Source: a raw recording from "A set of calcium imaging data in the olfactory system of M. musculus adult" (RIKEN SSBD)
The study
In vivo two-photon GCaMP imaging of sensory neuron cell bodies, their axon terminals in glomeruli, and mitral/tufted cells, comparing activity during nasal airflow and during odors at several dilutions.

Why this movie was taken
It is one trial of many in the collection, not chosen for its content. The mouse is living and tracheotomized, with artificial sniffing, one cycle per 0.6 s (inferred). The indicator is GCaMP3 in olfactory bulb mitral/tufted cells (dendrites in glomeruli, inferred). Odor: benzaldehyde 1:100 (inferred from the label), for 12 s. No stimulus or breathing trace exists; onset near 55 s, hence offset near 67 s, is inferred. Both panels show the same 465 x 24 µm strip (0.66 µm per pixel, enlarged 3x). Top: fluorescence, fixed contrast, lightly smoothed. Bottom: dF/F against the 48-53 s mean, 4 µm blur, offset not subtracted: black no change, red +30%, yellow +80%, white +150% or more, blue -25%, cyan -50%. Each of 259 frames averages 3 scans, 0.108 s apart, covering 48.0-75.9 s of an 81 s recording. No motion or bleaching correction, so tissue shifts can mimic signal.

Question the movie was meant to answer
Does fluorescence change along the strip around the odor period or with the sniff cycle, and if so where, when and in which direction?

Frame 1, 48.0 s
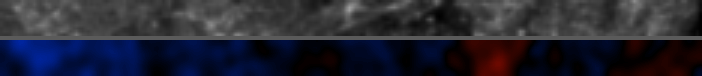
Mitral and tufted cells, the output neurons of the olfactory bulb, fill this strip with GCaMP3-labelled processes, probably mostly dendritic tufts in glomeruli. Each glomerulus gathers axons from sensory neurons sharing one odorant receptor. Their glutamate depolarizes the tufts, and calcium enters through NMDA receptors and voltage-gated channels, brightening GCaMP3, while periglomerular and granule cells supply inhibition that can lower firing and calcium. Because the mouse breathes through its trachea, the artificial sniff sets nasal airflow independently of the lungs. In other work, sensory neurons and mitral/tufted cells lock to the sniff rhythm even without odor, at least partly through mechanosensation [PMC7378796], so sniffing clean air can itself drive glomeruli. The experiment asks how benzaldehyde, expected near 55 s, adds to or suppresses that drive.

Now, before odor, the tissue is at rest but not uniform. The mottled neuropil, crossed by brighter oblique fibres, is mostly near its baseline mean. One patch about 40 µm wide, beside the dark gap, is roughly 10% above it, and the end of the strip beyond the oblique fibres is about as far below. The patch may be one glomerulus's dendrites caught in an active sniff phase or a spontaneous burst, but a single frame cannot separate either from noise or tissue movement; repetition every 0.6 s would favour sniff coupling.

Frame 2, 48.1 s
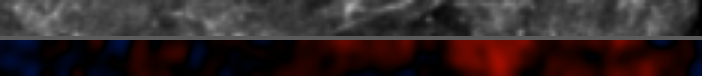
Calcium probably rises across many mitral and tufted cell processes at once, as expected if one artificial sniff is driving several glomeruli together. Within about 0.1 s the tissue at the far end, modestly below its mean before, returns close to baseline. The neuropil around the oblique fibres and beyond the patch climbs slightly above it. The patch beside the dark gap stays the most active and spreads to about 60 µm, so it was not just one frame's noise.

If this is sniff-driven, airflow-sensitive sensory neurons would be releasing glutamate onto the tufts; GCaMP3 can begin to brighten on this timescale, although its slower decay blurs individual spikes. The rise is nearly strip-wide, however, so a small focus shift, or a change in overall brightness, could produce much of it. The patch's excess over its neighbours is better evidence for local activity. Odor is not expected yet, and repetition at 0.6 s remains the test.

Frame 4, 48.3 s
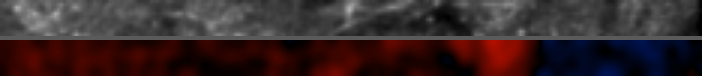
The mitral and tufted cell processes now split into groups with different time courses, so the interval does not look like one wave of calcium rising everywhere. Tissue on the oblique-fibre side of the dark gap, out to the end of the strip, climbs to slightly above its mean within 0.1 s and holds there. Processes beyond the active patch do the reverse, slipping from about 5% above the mean to a few percent below it over 0.2 s. The patch reaches about +20%, its strongest part about 40 µm wide with a sharp edge against the falling tissue, as a glomerulus-sized unit might have.

These opposite changes weaken the earlier idea of an overall brightness change. Different glomeruli could be peaking at different sniff phases, and falling below the mean need only be a trough, not inhibition. The fall is small enough for GCaMP3, whose calcium unbinds with a half-time near 0.13 s at 37 °C in vitro [PMC4630588], though tissue tilting through the focal plane could look similar.

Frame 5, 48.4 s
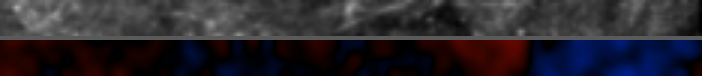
Calcium probably falls across most mitral and tufted cell processes in this 0.1 s, as it might in the waning phase of a sniff when airflow-driven glutamate release drops. The neuropil around and beyond the oblique fibres loses its slight elevation and breaks into a mottle around its mean, and only the end farthest from the patch stays a little above. The active patch dims to less than 10% above its mean but keeps its sharp edge. Beyond it, about 100 µm of tissue sinks to 5-8% below its mean.

The shared direction weakens my earlier reading of glomeruli with opposite time courses: they may differ in phase or level while following a common swing. Rise to fall has taken about 0.3 s, half the expected cycle, but one swing cannot establish sniff coupling. Fibres and puncta keep their places as the tissue dims, so sideways movement is unlikely to cause it, although a focus shift could contribute.

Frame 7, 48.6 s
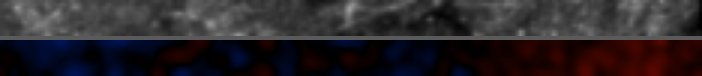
Activity passes from one set of mitral and tufted cell processes to another within 0.2 s, as a new sniff might drive it: the active patch fades and the processes beyond it then brighten. First, most of the strip dips a few percent below its mean and the patch keeps only about +3%. Then the roughly 100 µm beyond it, previously below the mean, climbs to about 5-8% above, strongest well away from the patch, whose sharp edge disappears. The end beyond the oblique fibres stays slightly low.

A sniff could excite these processes as the patch wanes, and changes of this size are within reach of GCaMP3. Dendrites and puncta hold their positions to within about 0.2 µm, so sideways movement does not explain the exchange, though a change of focus still might.

About one expected sniff cycle after the first frame, the patch has not regained its earlier level. Its excess then was probably a brief burst on top of any sniff drive, rather than something every cycle repeats.

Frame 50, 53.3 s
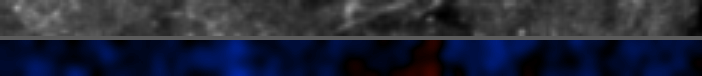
The mitral and tufted cell network has not moved to a new baseline. Since the last note it has swung around the same level about every 0.6 s, as expected if each sniff of clean air drives it, and one sweep is now visible in order. From a strip-wide trough, processes in the roughly 115 µm at the far end beyond the dark gap rise first, to about +10%. The oblique fibres follow, then the opposite end about 0.3 s after the start, each reaching 6-8%. All are back near or below their mean about 0.65 s after the first trough.

Airflow probably drives glomeruli at different phases, the far end leading by about 0.1-0.15 s. The processes move sideways by less than 0.05 µm at this rhythm, so a sideways shift cannot produce it. Rocking through the focal plane cannot be excluded.

The former active patch has lost its early excess and stays near or below its mean in this sweep, but over the whole interval it swings on the same rhythm by about 10%. A sniff-driven glomerulus that began with a brief burst fits.

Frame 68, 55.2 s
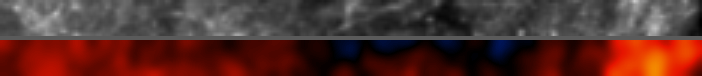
Benzaldehyde has probably begun to recruit mitral and tufted cells, most clearly at the far end beyond the dark gap. Through the preceding cycle these processes repeat their modest swing: up about 6%, then about 8% below their mean by 55.0 s. As they start up again, roughly 0.5 s after their last rise, they jump from near their mean to about +40%, with their brightest streaks near +55%, within 0.1 s, well above any earlier peak here.

The brightening fills about 65 µm with a fairly sharp edge, as one glomerulus might, and its streaks brighten in place, favouring calcium over tissue shift. The onset suggests that the first odor-laden sniff adds receptor-driven glutamate to the airflow drive.

The opposite half of the strip climbs to about +10-20% at the same moment, rather than lagging as before. That already exceeds its ordinary swings, so these processes are probably responding too, only less steeply. The oblique fibres stay near their mean, and this unevenness argues against an overall brightness change. One frame cannot show whether either response lasts.

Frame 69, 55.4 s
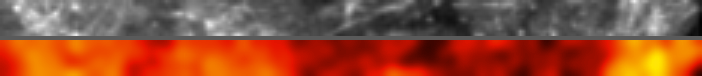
Benzaldehyde's recruitment of mitral and tufted cells now probably takes full hold in a second, larger group. Within about 0.1 s, processes in the roughly 200 µm at the end opposite the first responders climb from about +10-20% to about +40-50%, far above their pre-odor swings. Their bright puncta intensify without moving, favouring calcium over tissue shift. A slightly weaker zone divides the group, perhaps marking two glomeruli.

The first responders climb further, to about +60-80%, so their jump was not a one-frame flicker. The tissue between the two groups, including the former active patch, reaches only about +15-25%, apart from a small stronger spot near the oblique fibres.

This unevenness fits glomeruli with different receptor sensitivity and latency. Both groups began within the same sniff, so the second group's lag of about 0.1 s could reflect slower recruitment, or the far-end-first order of the earlier swings. Whether calcium holds between sniffs remains open.

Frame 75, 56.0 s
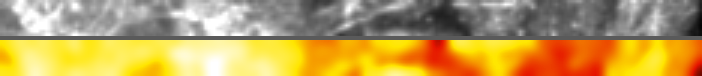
Benzaldehyde's drive onto mitral and tufted cells now probably arrives sniff by sniff, and calcium accumulates. The second group's inner zone, about 75 µm wide and nearest the oblique fibres, climbs to nearly +100% by 55.6 s and stays above about +80% for 0.3 s. The outer zone sags slightly, while the first responders halve to about +35%. The first responders then turn upward at 55.8 s, and by 55.9 s all rise, roughly 0.65 s after the first jump, near one expected sniff cycle. By 56.0 s the inner zone reaches +110-135%, the outer zone about +100% and the first responders only their earlier +70-80%.

This answers whether calcium holds between sniffs: it depends on the glomerulus. Sustained firing could bridge the gap, with GCaMP3 decay adding some persistence. The far end again leads by about 0.1 s, the order seen before odor, so part of the earlier lag probably reflects fixed differences in sniff phase.

Tissue beside the dark gap joins at about +70-80%, and even weak zones gain 20-25%. Out-of-focus neuropil light may add to this shared step, but bright structures keep their places.

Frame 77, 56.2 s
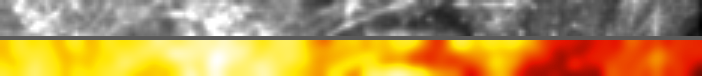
The mitral and tufted cell groups come off their second odor-period rise at different rates, repeating the order of the previous cycle. The first responders lose height first, from about +75% to +45% within 0.2 s. The second group's inner zone stays near its peak through 56.1 s and has barely eased by 56.2 s, while its outer zone slips modestly. Processes around the oblique fibres edge upward, and those beside the dark gap rise slightly before falling a little.

This repetition supports glomerulus-specific timing: inner-zone cells probably keep firing between sniffs, whereas drive to the first responders wanes, perhaps through sensory adaptation or local inhibition.

The first responders' fall of about 30 points is more than twice their clean-air swing, and the weak zone beside them drops from about +45% to +25%. Odor has therefore enlarged the sniff-locked swing, as expected if each sniff delivers benzaldehyde to the receptors. The fall corresponds to a time constant near 0.4 s, slower than GCaMP3's own calcium unbinding at body temperature [PMC4630588], so tissue rocking is not needed to explain it.

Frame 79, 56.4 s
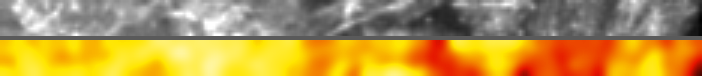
The first responders at the far end probably begin a third odor-period cycle while the second group is still declining. At 56.3 s nearly all mitral and tufted cell processes dim: the second group's outer zone drops to about +65-80%, its inner zone eases towards +100%, and the first responders reach about +35-40%. Within the next 0.1 s the first responders rebound to about +65-70%, and the weak zone beside them climbs from about +25% to +40-45%. The second group barely changes.

The rebound comes about 0.6 s after the last rise, supporting sniff-locked drive, and the far end leads again.

The weak zone's gain within 0.1 s already exceeds its whole clean-air swing, and the first responders' gain is more than double theirs, while their streaks stay in place. Each odor-laden sniff therefore probably drives these glomeruli harder than clean air did. Their trough also stays well above baseline, so odor-evoked calcium persists beneath the swing.

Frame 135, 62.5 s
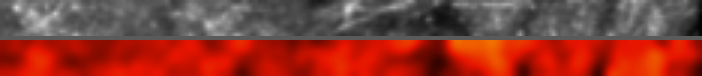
Mitral and tufted cells probably adapt to benzaldehyde while the odor, if the inferred timing is right, is still flowing. Across a full swing, the second group's inner zone now ranges only from about +15% to +40%, down from +100% or more. The first responders range from about +10% to +45%, so the odor-evoked calcium that stayed high between their peaks has mostly gone.

The loss is uneven: the second group falls most, and the zone beside the dark gap, at about +20-45%, is now slightly the highest. That erases the early ranking and argues against bleaching alone; fibres and puncta also remain in place. In other work, most mitral cells adapted during continuous odor, to about half their peak on average by 15 s [PMC5719977], and habituation after 30 s of odor was traced mainly to weaker sensory input [PMC4585128]. Desensitizing sensory neurons, presynaptic inhibition of their terminals or growing local inhibition could all contribute, as could a weakening odor supply.

The roughly 0.6 s swing persists, and the far end still peaks and falls about 0.1 s before the second group. At about 20-30 points in most zones it is still at least twice its pre-odor size, so odor continues to drive the cells sniff by sniff even though the level beneath has fallen.

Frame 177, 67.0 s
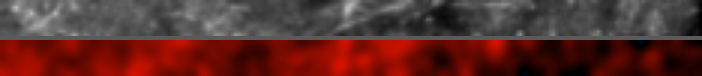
Mitral and tufted cells still hold a modest benzaldehyde response at the inferred odor offset. Since 62.5 s the oblique fibres and the second group's outer zone have stayed on a plateau, averaging about +25%, and slip only in the last cycle. Over that cycle the first responders swing from about baseline to +30%, and the second group from about +5-15% to +30-40%. The zone beside the dark gap now swings between about +13% and +27%, and the oblique fibres between about +15% and +35%.

The decline is therefore no longer shared. The first responders and the weak zone beside them have lost about half their average since 62.5 s, while the fibres and outer zone lost little. Glomeruli probably adapt to different depths, so those with the steadiest sensory input keep a sustained response. A dwindling odor supply alone should have lowered all of them together.

The swing of roughly 0.6 s remains about twice its pre-odor size in most zones, and the far end still falls first. Odor is probably still reaching the nose with each sniff, and no effect of its removal is visible yet.

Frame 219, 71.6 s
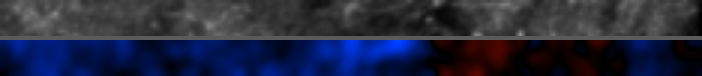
Mitral and tufted cells lose their benzaldehyde response abruptly just after the inferred offset, and most processes then sink below their pre-odor level. The sniff peak due near 67.4 s appears clearly only in the second group's inner zone, at about +20%. The oblique fibres, outer zone and first responders instead fall through baseline by about 67.7 s, so ending the odor probably removes the remaining drive within about a sniff.

The undershoot lasts. At 71.6 s the second group is about 5-15% below its mean and the oblique fibres about 15%, 20% or more along the brightest ones. The first responders are mostly 5-12% below. The zone beside the dark gap dips to about -10% near 68 s but has recovered, now swinging around baseline by about 10-14 points.

Adapted sensory neurons may release less glutamate in clean airflow, or granule and periglomerular inhibition may outlast the odor. In other work, suppression of mitral/tufted calcium nearly always came with reduced glutamate input [PMC8059884], which favours the first. The drop starts with odor offset and differs between zones, making bleaching or slow focal drift a poor main cause.

The 0.6 s swing returns at about half its pre-odor size in the fibres and outer zone, as weaker airflow drive would predict.

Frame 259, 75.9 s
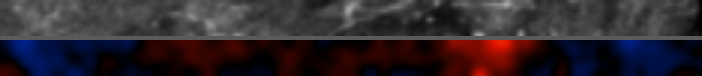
Mitral and tufted cells recover unevenly from their post-odor dip, and clean-air activity now concentrates in one glomerulus-sized zone. About 50 µm beside the dark gap has swung every 0.6 s through this interval, peaking near +18% from 72.8 to 74.0 s, easing, then climbing again to about +20%, +25-35% at its brightest, in about 0.2 s and holding most of it. The far end rises with it from about -12% to baseline, then sinks. The second group's inner zone and the fibres follow about 0.1 s later, from 7-10% below baseline to about +3-6%; the outer zone stays below.

This fits glomeruli regaining input or shedding inhibition at different rates. The fibres climb steadily from about -15%, while the outer zone and far end average 7-10% below baseline throughout. Such a reversal in the deepest dip argues against bleaching as its main cause.

The active zone is the 48.0 s patch. Its repeated peaks at the sniff interval support an airflow-driven glomerulus whose gain waxes and wanes over seconds, perhaps as inhibition or its input changes. The far-end-first sequence also survives the odor.

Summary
Sensory neurons sharing one odorant receptor converge on glomeruli. Their glutamate excites mitral and tufted cells, raising the dendritic calcium that GCaMP3 reports, while local inhibition limits it. Before odor (48-55 s), these processes swung by about 10% peak to peak every 0.6 s, the far end beyond the dark gap leading by 0.1-0.15 s. At 55.2 s the far end jumped to about +40%. By 55.4 s the group at the opposite end reached +40-50%, and by 56.0 s its inner zone reached +110-135%. Activity stepped up and down with an enlarged swing, then declined, probably through adaptation or inhibition: by 62.5 s most zones ranged between about +10% and +45%.

A modest plateau near +25% lasted in the fibres and outer zone until about 67 s, while the far end kept declining. Then most zones fell through baseline within about 0.7 s, so odor removal probably ended the response. The fibres undershot to about -15% and recovered over 8 s; the outer zone and far end stayed modestly low. From 72 s the zone beside the dark gap was again active with each cycle.

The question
The movie largely answers it. Fluorescence rises almost strip-wide from 55.2-55.4 s, unevenly, peaks at 56-57 s, declines during the odor, collapses just after 67 s and undershoots in most zones. Streaks and puncta brighten in place, favoring calcium. Three other benzaldehyde trials of this field repeat the onset, plateau, offset and undershoot. No stimulus trace or odor-free trial is available, so attribution to benzaldehyde still rests on inferred timing.

A rhythm of 0.6 s runs before, during and after odor in every zone, matching the expected sniff cycle. It is two to three times larger during odor in most zones, and half its pre-odor size afterwards in the fibres and outer zone. Sideways movement at this rhythm is under 0.05 µm. Sniff-driven calcium is therefore the best explanation; rocking through the focal plane may add to it but should not follow the odor this way. Without an airflow trace, the coupling remains inferred.

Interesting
1. Zones differed in latency, peak and decline: the far end led and adapted steadily, the second group peaked highest, and the fibres and outer zone kept a plateau. This could reflect receptor affinity, adaptation or local inhibition. I am confident of the differences, less of their cause. Imaging sensory terminals and mitral/tufted dendrites together across dilutions would help.

2. Clean-air activity fell below its pre-odor level after odor, and the swing shrank with it in most zones. The fibres dipped deepest; the zone beside the gap dipped briefly and recovered first. Reduced airflow drive from adapted sensory neurons fits both, and lasting inhibition could add to it. Confidence is fairly high for the undershoot, which recurs across trials, and moderate for the cause. Imaging sensory terminals in clean air after odor, then blocking GABA receptors locally, would test it.

3. The zone beside the gap changes its clean-air activity over seconds: a brief excess at 48.0 s, then repeated 0.6 s peaks from 72 s. It is probably an airflow-sensitive glomerulus under slow control. The early excess is absent from the other three trials, while the late rise is clear in one of them, so confidence is moderate. Stopping or varying the artificial airflow, with breathing recorded, would separate airflow drive from spontaneous bursting.

